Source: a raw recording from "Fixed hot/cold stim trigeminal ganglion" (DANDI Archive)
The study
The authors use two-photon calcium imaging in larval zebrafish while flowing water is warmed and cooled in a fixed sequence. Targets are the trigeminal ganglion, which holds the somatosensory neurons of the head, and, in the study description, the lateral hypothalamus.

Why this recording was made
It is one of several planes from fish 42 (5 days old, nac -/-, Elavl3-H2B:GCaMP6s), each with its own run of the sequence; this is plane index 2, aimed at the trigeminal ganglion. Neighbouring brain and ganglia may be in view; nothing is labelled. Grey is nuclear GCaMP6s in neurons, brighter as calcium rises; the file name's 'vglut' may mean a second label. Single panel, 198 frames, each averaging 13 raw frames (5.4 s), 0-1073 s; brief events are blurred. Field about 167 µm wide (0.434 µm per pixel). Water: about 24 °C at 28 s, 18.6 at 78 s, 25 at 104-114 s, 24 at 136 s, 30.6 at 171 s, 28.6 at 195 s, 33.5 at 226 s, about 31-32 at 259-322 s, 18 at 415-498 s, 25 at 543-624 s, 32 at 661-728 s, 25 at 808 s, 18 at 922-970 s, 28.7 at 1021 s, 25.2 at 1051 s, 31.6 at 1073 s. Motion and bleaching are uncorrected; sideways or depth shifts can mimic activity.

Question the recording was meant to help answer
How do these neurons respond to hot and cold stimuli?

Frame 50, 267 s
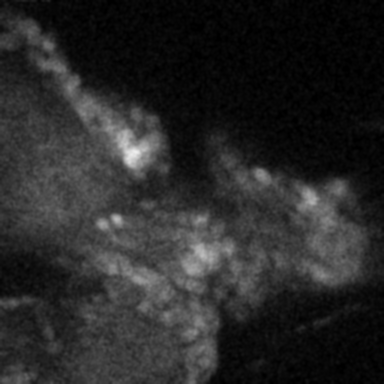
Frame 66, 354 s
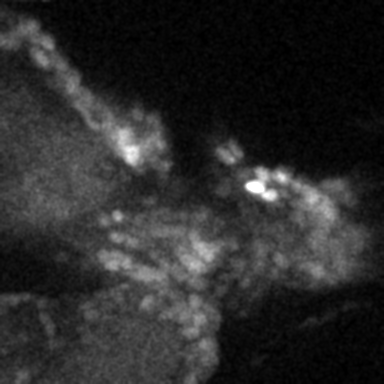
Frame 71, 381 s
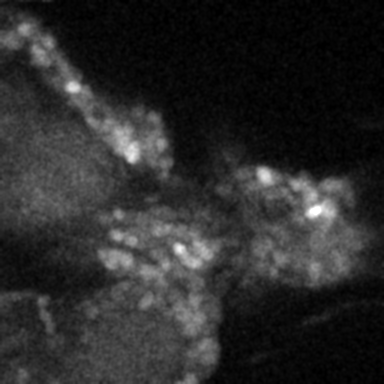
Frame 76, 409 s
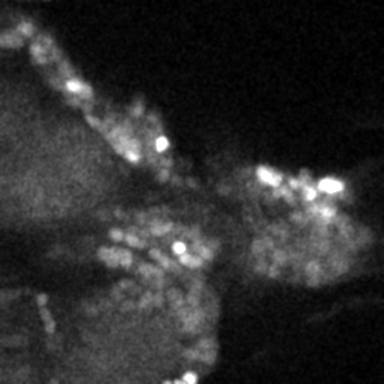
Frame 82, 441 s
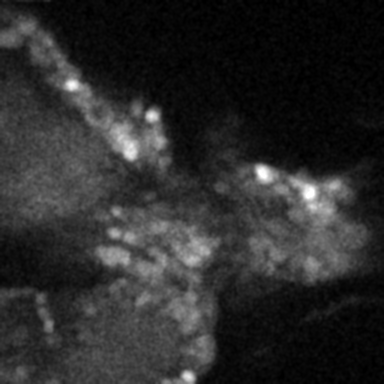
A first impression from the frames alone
A fixed posterior ensemble fires all-or-none bursts, led by the same two nuclei, mostly when water has warmed. Seen: four or more nuclei light up together at 174-180, 659-675 and 997-1013 s. Smaller bursts occur at 218, 272 and 1073 s. In the large bursts the brightest two nuclei lie at nearly the same two positions, so this looks like a stereotyped group. The bursts start and stop jointly and do not follow the warm plateaus: the group is silent for most of 259-322 and 681-728 s. Views at 550-577 s match the burst plane but lack bright nuclei, so focus alone is a poor explanation. Inference: a shared trigger (movement, touch, efferent or electrical coupling) whose probability rises in warmth, or strongly adapting heat-gated neurons. The group could be anterior lateral line rather than trigeminal. The earlier summary reports similar bursts at 25 °C in another fish, which argues against a pure heat sensor.

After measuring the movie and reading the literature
Sensory cluster bursts together, mostly in warm water
In three larval zebrafish, a cluster of sensory neurons beside the brain repeatedly lit up together for a few seconds, mostly in warm water and in two of the fish often just after warming, but the cause, whether heat, the fish's own movement or something else, could not be settled.

What triggers these bursts is not shown: tail movement, flow, labels and raw-frame timing were unavailable.

A compact lobe at the rear of the imaged cranial ganglion behaves as a group. In the main movie at least five nuclei brighten together at 174-180, 659-675 and 997-1013 s, with weaker events at 218, 272 and 1073 s. The image changes with depth during the run, so I compared burst frames with frames whose brain image matched best. There the nuclei are dark, while neighbouring ganglion and brain nuclei hardly differ. This is calcium activity, not focus. The same members recur (r 0.73-0.96 in six burst frames, against 0.25 or less in four quiet ones), and the neighbouring plane shows the same pattern in four of four. Bursts are graded, not all-or-none. 'Together' means within one 5.4 s average, which could hide an order among cells.

Groups like this burst in five of the six movies, in all three fish; the exception is plane 4 of fish 42. Of 41 onsets, 32 are above 28 °C (14.1 expected by shifting in time) and one is below 20 °C (7.9 expected). Twenty-four follow at least 2.5 °C of warming in 30 s (7.9 expected): 16 of 22 in fish 42, 6 of 12 in fish 45, but only 2 of 7 in fish 80. So warmth matters, yet it is not the whole trigger. Fish 80 bursts while water cools and near 25 °C, and in fish 42 the same ramp acts at different times, or not at all, in different runs.

A trigger such as the larva's own movement would explain this, and I prefer it at about 40%. Bursts correlate weakly with image jitter away from the ganglion once temperature is removed (partial r 0.16-0.29 in five of five movies; three of five in an earlier version). But only 14 of 41 onsets have high jitter (8.1 expected), and neither the main movie nor fish 80 or 45 is significant by that count. Adapting warm-sensitive afferents, at about 30%, remain a close rival; synchrony made in the ganglion and flow disturbance are also open. The lobe may be anterior lateral line, which lies against the trigeminal ganglion, but that is inferred.

The record has no paper and searches found none. The nearest print, PMC10423815, describes touch and flow responses of these ganglia and unexplained spontaneous trigeminal transients. What is left as new is joint bursting of one cluster, biased to warm water, in three fish. A practical warning follows: averaging over warm ramps could label such cells heat sensors. Tail recording, paralysis and a lateral-line label would decide.

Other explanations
1. Adapting warm-sensitive afferents, about 30%. For: the counts above; the warming link holds in fish 42 at all 9 window and threshold choices tried and in fish 45 at 7 of 9. Against: fish 80 shows it in 0 of 9; ramps missed or answered at different times in fish 42; one burst at 19 °C (plane 1, 915 s); abrupt joint start and stop. Not tested: per-cell latency or threshold in raw frames.
2. Synchrony made in the ganglion (coupling, efferent drive), about 15%. For: fixed members; most onsets lack clear jitter. Against: the weak jitter correlation. Needs paralysis or recordings of efferents; not possible here.
3. Mechanical disturbance from the flow system, about 12%. For: could drive a whole cluster and jolt the image. Against: times differ among nearly identical sequences. Flow was not recorded.
4. Focus, drift, averaging or display artefact, about 3%. Against: depth-matched frames lack the nuclei and neighbours do not change; jitter at bursts is mostly 0.1-0.5 px, far below a nucleus. Averaging 13 raw frames could make sequential or brief firing look simultaneous, so 'joint' means within about 5 s. The fixed contrast clips only a few bright pixels.

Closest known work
NEAREST: PMC10423815 (opened, passages): GCaMP6s imaging of trigeminal and anterior lateral line ganglia in paralysed larvae. Same: the same neighbouring ganglia, a caption describing the border between them, anterior lateral line cells answering head stimulation and water jets, and strong spontaneous trigeminal transients of unknown source (authors propose a pattern generator or efferent input). Differs: paralysed, no thermal sequence, no synchronous cluster bursts in the passages read. Left as new: a fixed cluster bursting jointly during a thermal sequence, biased to warm water.
PMC6947483 (opened, passages): posterior lateral line; efferents copy the motor signal and suppress one hair-cell polarity in fictive swimming. No thermal stimulus.
PMC8530527 (opened, passages): argues that lateral line afferents still carry self-generated feedback in swimming. Posterior ganglion, spikes, no thermal stimulus.
PMC5868122 (abstract opening only): dopaminergic projections to peripheral sense organs, a possible efferent route.
PMC10687225 (abstract opening only): developmental warming reduced routine swimming, so it does not support the inferred step from acute warming to movement.

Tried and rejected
- First version of this report said the warming link was confined to fish 42. That was an error of method: fish 45 drifts after about 300 s and one fixed mask missed later bursts (7 onsets, 2 after warming). With a second mask after 300 s it has 12 onsets, 6 after warming.
- The first version put movement at 60%; the per-onset jitter count (14 of 41) lowered it.
- The 2.5 °C in 30 s rule was chosen after seeing the data; 9 variants are in a check. Planes of one fish are not independent animals (n = 3 fish).
- Raw frame-to-frame decorrelation as motion proxy: r = 0.07 in main, no link. Jitter against neighbouring frames without temperature control was positive in all five movies but confounded. Controlled versions: 3 of 5 (main 0.21, plane 0 0.20, plane 1 0.12 p 0.07, fish 80 0.33, fish 45 0.05 p 0.30) and 5 of 5 (simpler temperature model, new masks).
- Sharpness drop: significant only in plane 1.
- Coactive brain cells: z 3.5-6.3, no multiple-comparison control, not used.
- Onset order: not possible at 5.4 s a frame.
- Searches on thermal sensing and lateral line gave no matching report.

